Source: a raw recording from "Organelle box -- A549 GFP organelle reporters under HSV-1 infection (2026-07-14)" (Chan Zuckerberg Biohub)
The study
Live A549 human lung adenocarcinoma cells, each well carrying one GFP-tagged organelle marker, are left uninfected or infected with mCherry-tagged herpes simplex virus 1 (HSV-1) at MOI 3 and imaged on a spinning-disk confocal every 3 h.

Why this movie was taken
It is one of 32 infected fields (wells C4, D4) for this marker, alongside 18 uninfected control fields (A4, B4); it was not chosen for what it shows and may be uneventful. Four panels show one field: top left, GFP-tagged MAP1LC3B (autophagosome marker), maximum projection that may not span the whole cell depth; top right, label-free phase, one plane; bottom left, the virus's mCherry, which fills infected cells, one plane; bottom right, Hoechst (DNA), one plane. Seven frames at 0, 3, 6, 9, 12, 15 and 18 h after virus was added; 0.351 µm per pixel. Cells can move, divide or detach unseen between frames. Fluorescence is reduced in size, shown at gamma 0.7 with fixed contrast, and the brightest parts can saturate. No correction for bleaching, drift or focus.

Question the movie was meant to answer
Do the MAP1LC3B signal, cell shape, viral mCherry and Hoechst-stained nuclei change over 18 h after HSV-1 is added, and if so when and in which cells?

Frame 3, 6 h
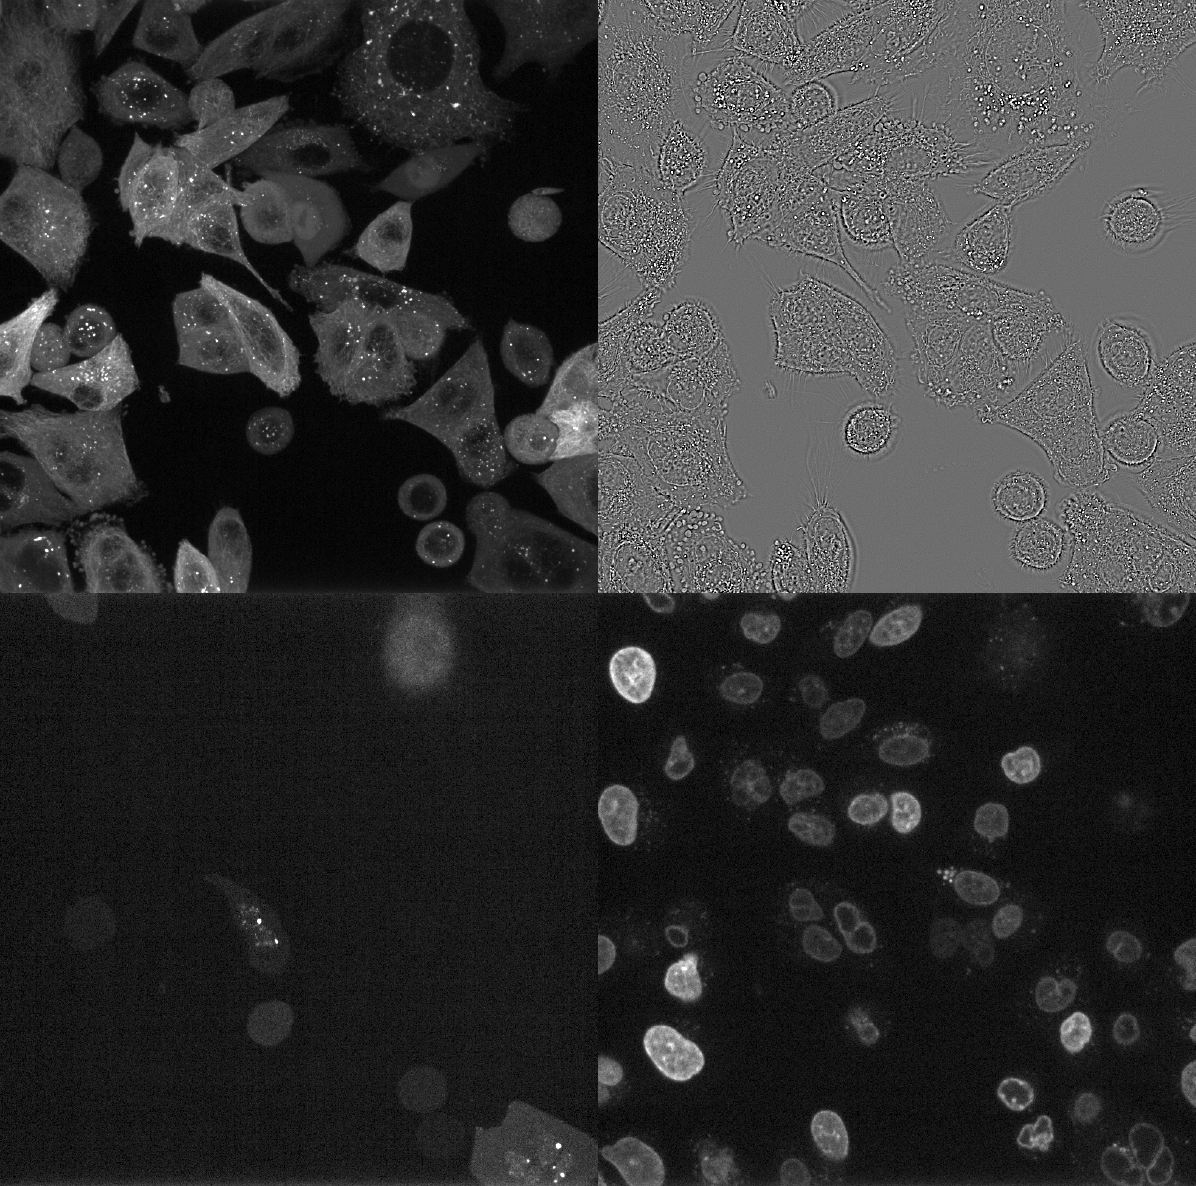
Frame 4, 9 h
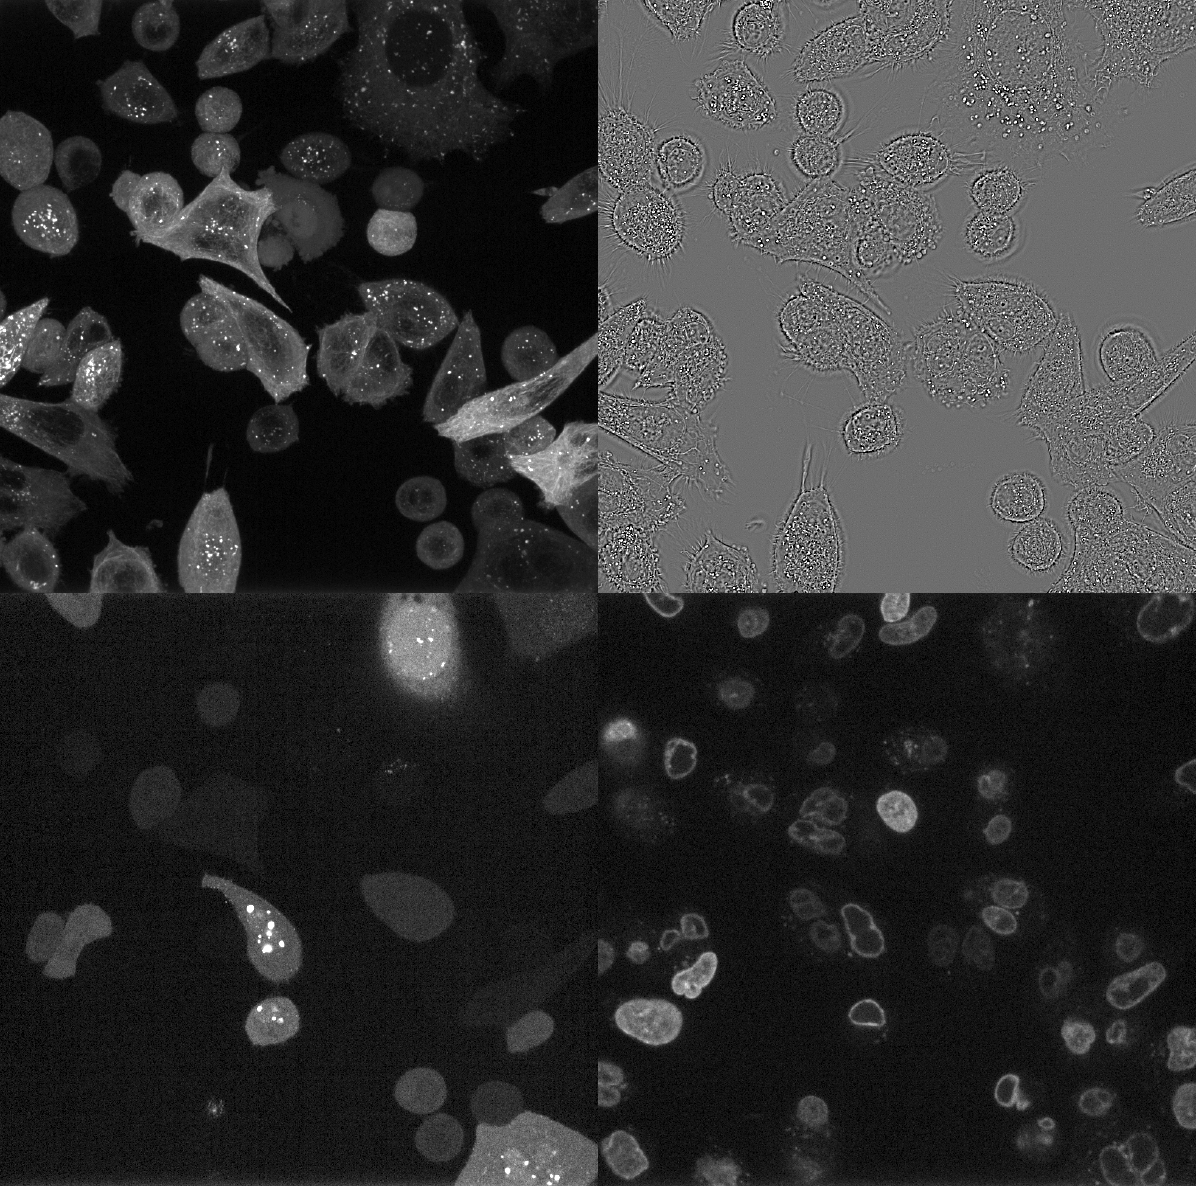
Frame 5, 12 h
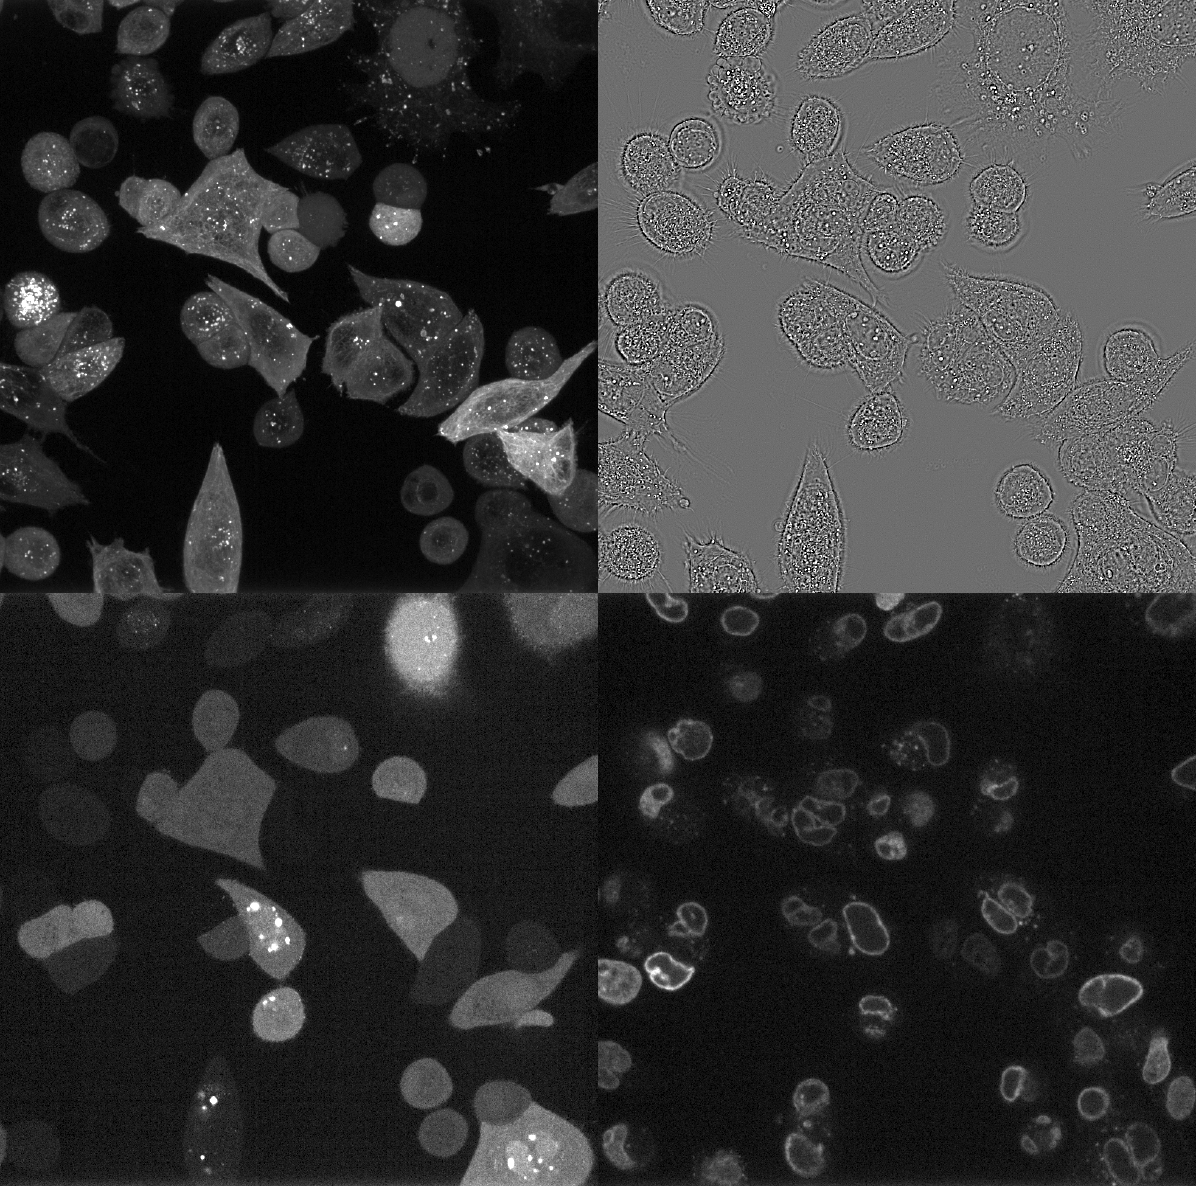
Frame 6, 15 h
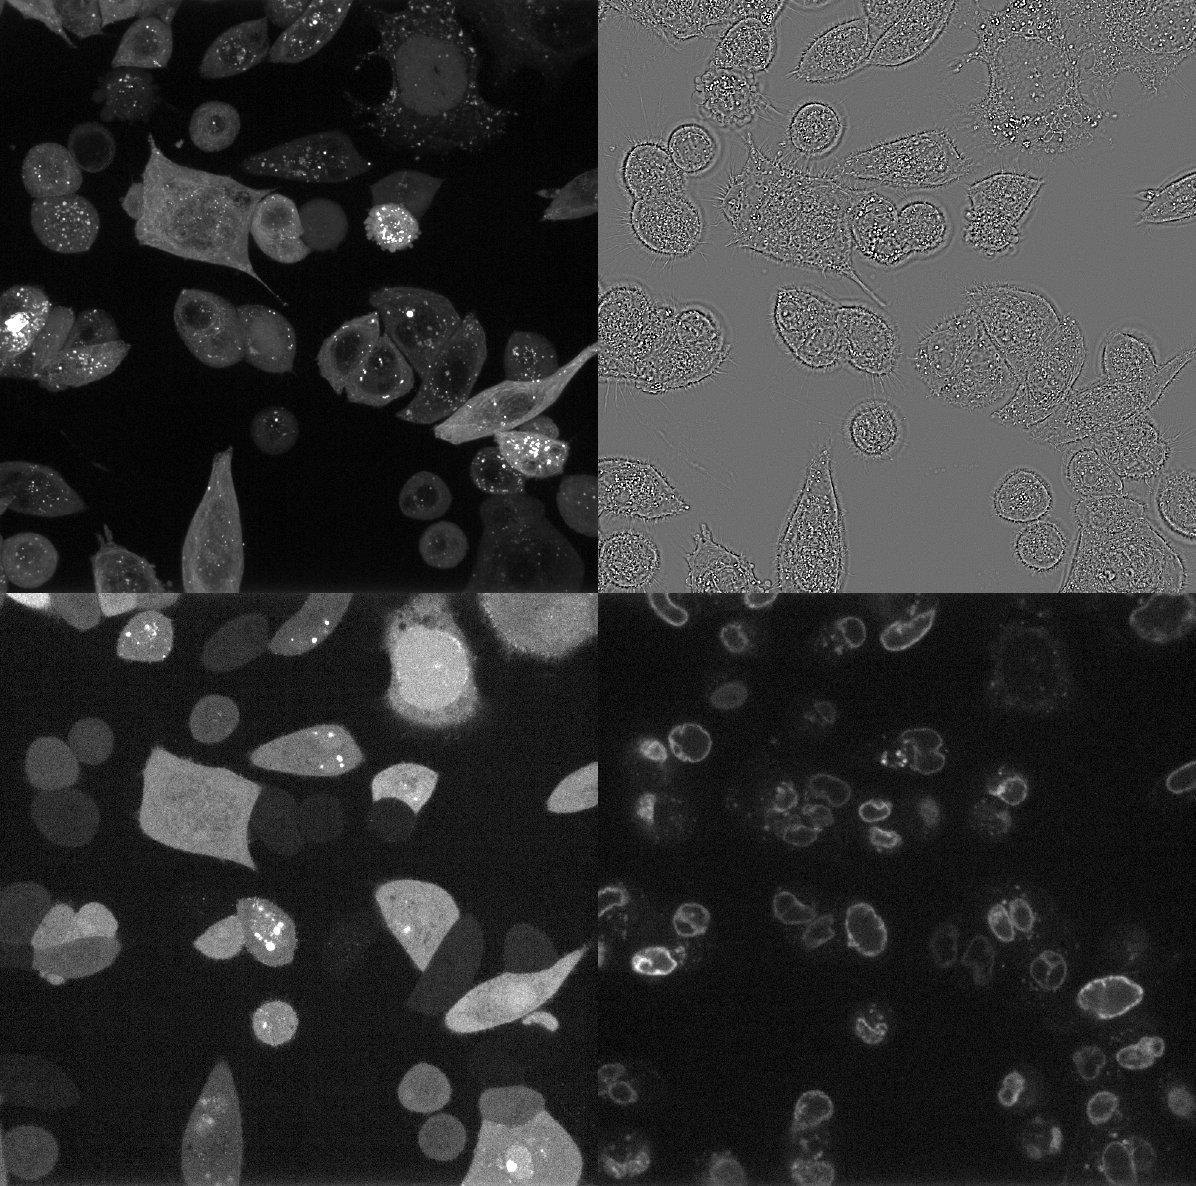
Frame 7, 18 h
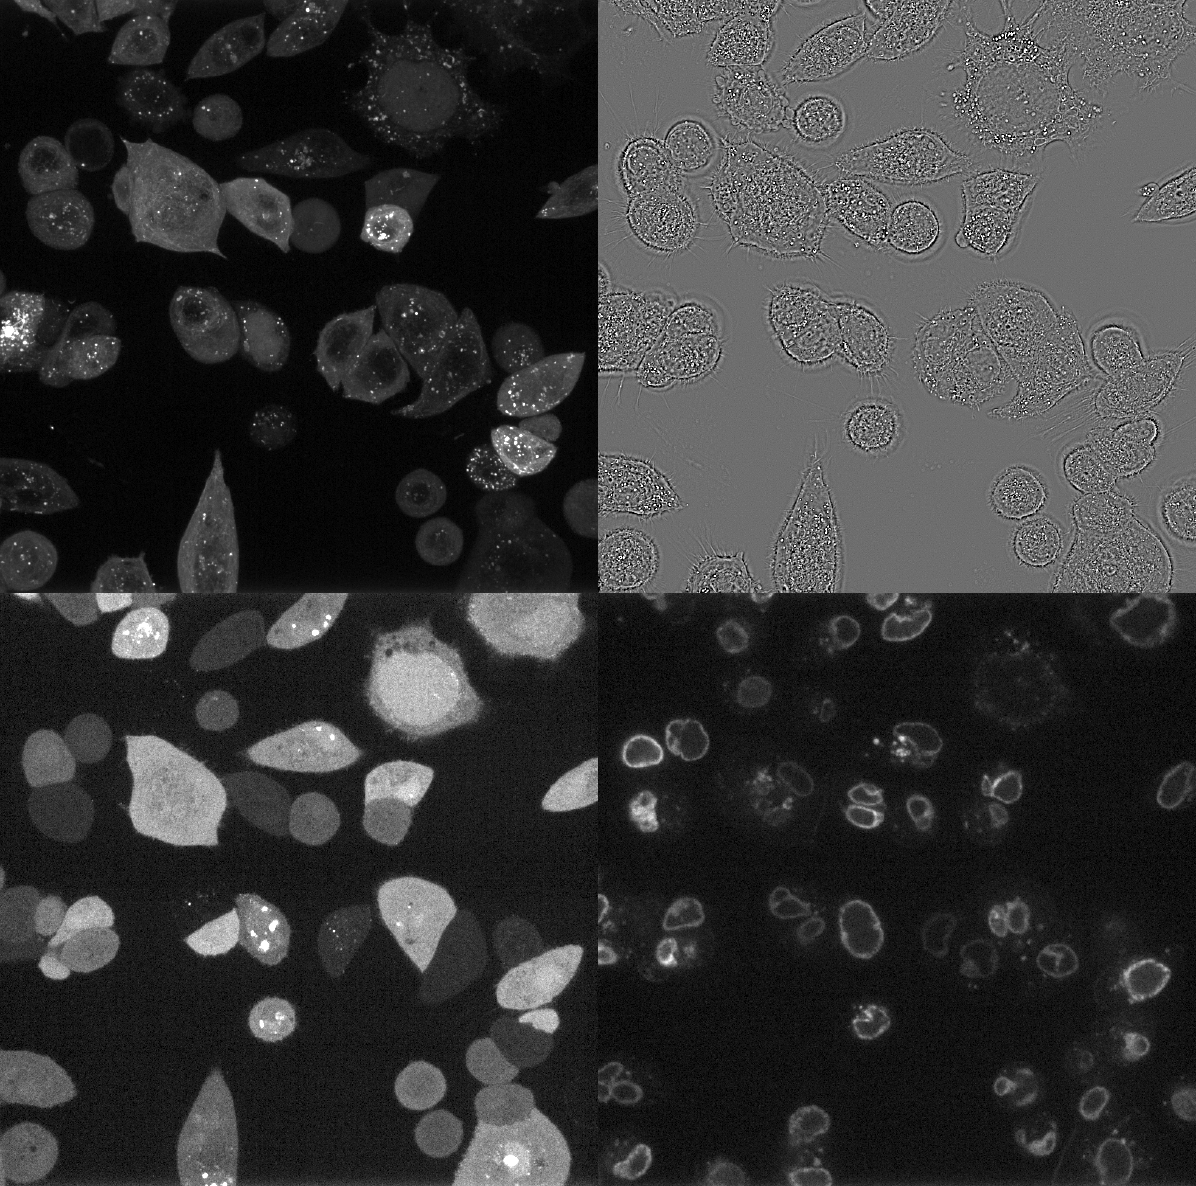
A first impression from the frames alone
MAP1LC3B puncta fill some late cells before mCherry rises, and those cells touch brighter infected neighbours. Seen: three cells become packed with MAP1LC3B puncta (left cell at 12 h, the other two at 15 h) while mCherry is absent or barely detectable. The two late ones then gain reporter at 18 h with puncta still present. Each lies against or very near a clearly mCherry-positive cell. Established: puncta can mean new LC3 lipidation or stalled lysosomal clearance. Inference: this could be an early infection stage, or a response to a neighbour's signals or material before the cell's own viral expression is visible. Three cells in a crowded field could touch positives by chance.

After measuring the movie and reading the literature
Autophagy spots peak as herpes reporter first appears
In living lung cells infected with herpes simplex virus, spots of an autophagy marker rose in 59 of 74 tracked cells at the 3-hour step when the virus's red reporter first became detectable, with no clear rise earlier and no sign that a red neighbour mattered.

Herpes simplex virus 1 is known to stir up autophagy early and then counter it. The first reader saw three A549 cells fill with GFP-LC3B puncta while viral mCherry was barely visible, each beside a red cell.

The cells are there. Spot fraction reaches 0.17 in A and 0.21 in C at 15 h; B is packed and partly saturated at 12 h. mCherry is then 34, 13 and 6 units, and all are clearly red by 18 h. A is already dimly positive, so strict precedence fits two of three, both near the detection limit. B's earlier identity is uncertain.

I tracked 96 cells in four infected fields from two wells and aligned them to first mCherry. Spots rise at onset in 59 of 74 cells (median 0.064 to 0.126), in all four fields, then partly fall. The peak survives clock correction and shuffling of onsets. Uninfected discs stay near 0.025 from 3 h, and mCherry-negative discs in infected wells exceed them from 3 h.

Several results limit this. There is no rise from two frames before to one frame before (17 of 31), so a general lead over the reporter is not shown; 23 of 74 cells are packed one frame early. Packed negative cells turn red no more often (22 of 26) than all initially negative cells (74 of 85). A stricter threshold shrinks the onset rise to 43 of 77. At 18 h the few late cells remain spotty, so the fall is not universal. With 3 h sampling and an unknown reporter promoter, viral genes may already be active before mCherry is seen.

The projection matters. It keeps puncta from every depth but does not sum cytosol, so rounding could raise spot fraction. Cell A argues against this, being round at 9 h without puncta, but my rounded-control test failed and rounding stays the main rival. Single-plane mCherry could also delay apparent onset.

The neighbour idea finds no support. Across 119 mCherry-negative cell-frames, puncta do not follow nearby red area (-0.03, p=0.62); 18 of 35 packed and 42 of 84 non-packed have a red neighbour, and 14 packed have none. A lone D4 cell fills at 9 h. Small contact effects or diffusible signals remain possible; interferon-linked LC3 clusters in antigen-negative neurons are a precedent.

My commitment, about 65%: a phase of the cell's own infection around reporter onset. That cause is inferred; new autophagosomes and blocked clearance were not separated. The record reports nothing on this. What may be new is only the per-cell timing. Imaging every 10 min with an immediate-early reporter, bafilomycin and UV-inactivated virus would decide.

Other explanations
1. Rounding, stress or projection, about 22%. A maximum projection keeps puncta from all depths but does not sum cytosol, so a rounded cell can gain spot fraction without brighter GFP. The check on cells with nearly unchanged GFP (17/23 rise; 32/39 with falling and 10/12 with rising GFP) therefore does not exclude it. Against: A is already round at 9 h with spots 0.005 and fills only by 15 h; the D4_1 lone cell and C are not spherical when packed. My control for rounding failed: bright-Hoechst objects in controls mixed dead, mitotic and ordinary nuclei, and 4 of 28 exceeded 0.10.
2. Neighbour-driven response, about 7%. For: A, B and C touch positives, and mCherry-negative discs rise in infected wells. Against: 119 negative cell-frames, within-frame rank correlation -0.03, p=0.62; a red neighbour beside 18/35 packed and 42/84 non-packed; 14/35 packed have no red pixels near. Small effects (r below about 0.2) and diffusible signals are not excluded.
3. Detection artefact, about 4%. Single-plane mCherry can miss a cell and delay its apparent onset; A and B nuclei are partly out of focus. Bleed-through is too small.
4. Pre-existing spotty cells, about 2% as the whole cause; true for some, such as M11 (0.22-0.25 throughout, never red).

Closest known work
Nearest: PMC9655901 (opened in passages), a review: autophagic flux is usually stimulated early in HSV-1 infection and viral proteins counter it. Same: early rise. Differs: no per-cell alignment to a live reporter in the passages; that timing is all that is left as new.
PMC11311385 (opened in passages): early xenophagy with falling LC3-I and LC3-II, immunoblots of neuroglioma cells and keratinocytes, 4-24 h. Bulk.
PMC12294389 (opened in passages): cytoplasmic GFP-LC3 puncta in infected HOG cells, 6 h, MOI 40. Fixed cells.
PMC6401484 (opened in passages): LC3 clusters mainly in antigen-negative neurons near infected ones, interferon-linked; authors note undetected infection is possible. Resembles the neighbour idea; differs in tissue, and contact showed no link here.
PMC3416809 (opened in passages): GFP-LC3 in HSV-1-infected L and gro29 fibroblasts, virion co-localisation; no onset timing in the passages.
PMC7948757 (opened in passages): live dual-reporter staging including lysosomes; no LC3 passage found.
PMC5676043 (opened in passages): 400 tagged host proteins tracked live; no LC3 result in the passages.
PMC5671993 and PMC10901367 (abstract only): onset of viral gene expression varies between cells.

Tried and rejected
Automatic segmentation over-splits large cells, so timing used hand tracks, unblinded and by one analyst; some identities are uncertain. Segments, used only for population comparison, agree (negative 0.077, control 0.032 at 9 h). GFP level as driver: rank correlation -0.12, p=0.83 for a positive link. Hoechst rim as an independent infection sign: inconclusive by eye; some packed negative nuclei are rimmed (D4_1 'a'), others smooth. Rounded-control test: failed, see rivals. Cell area as a shape proxy was computed in a check but not analysed. Threshold 30: rise close to even (43/77).

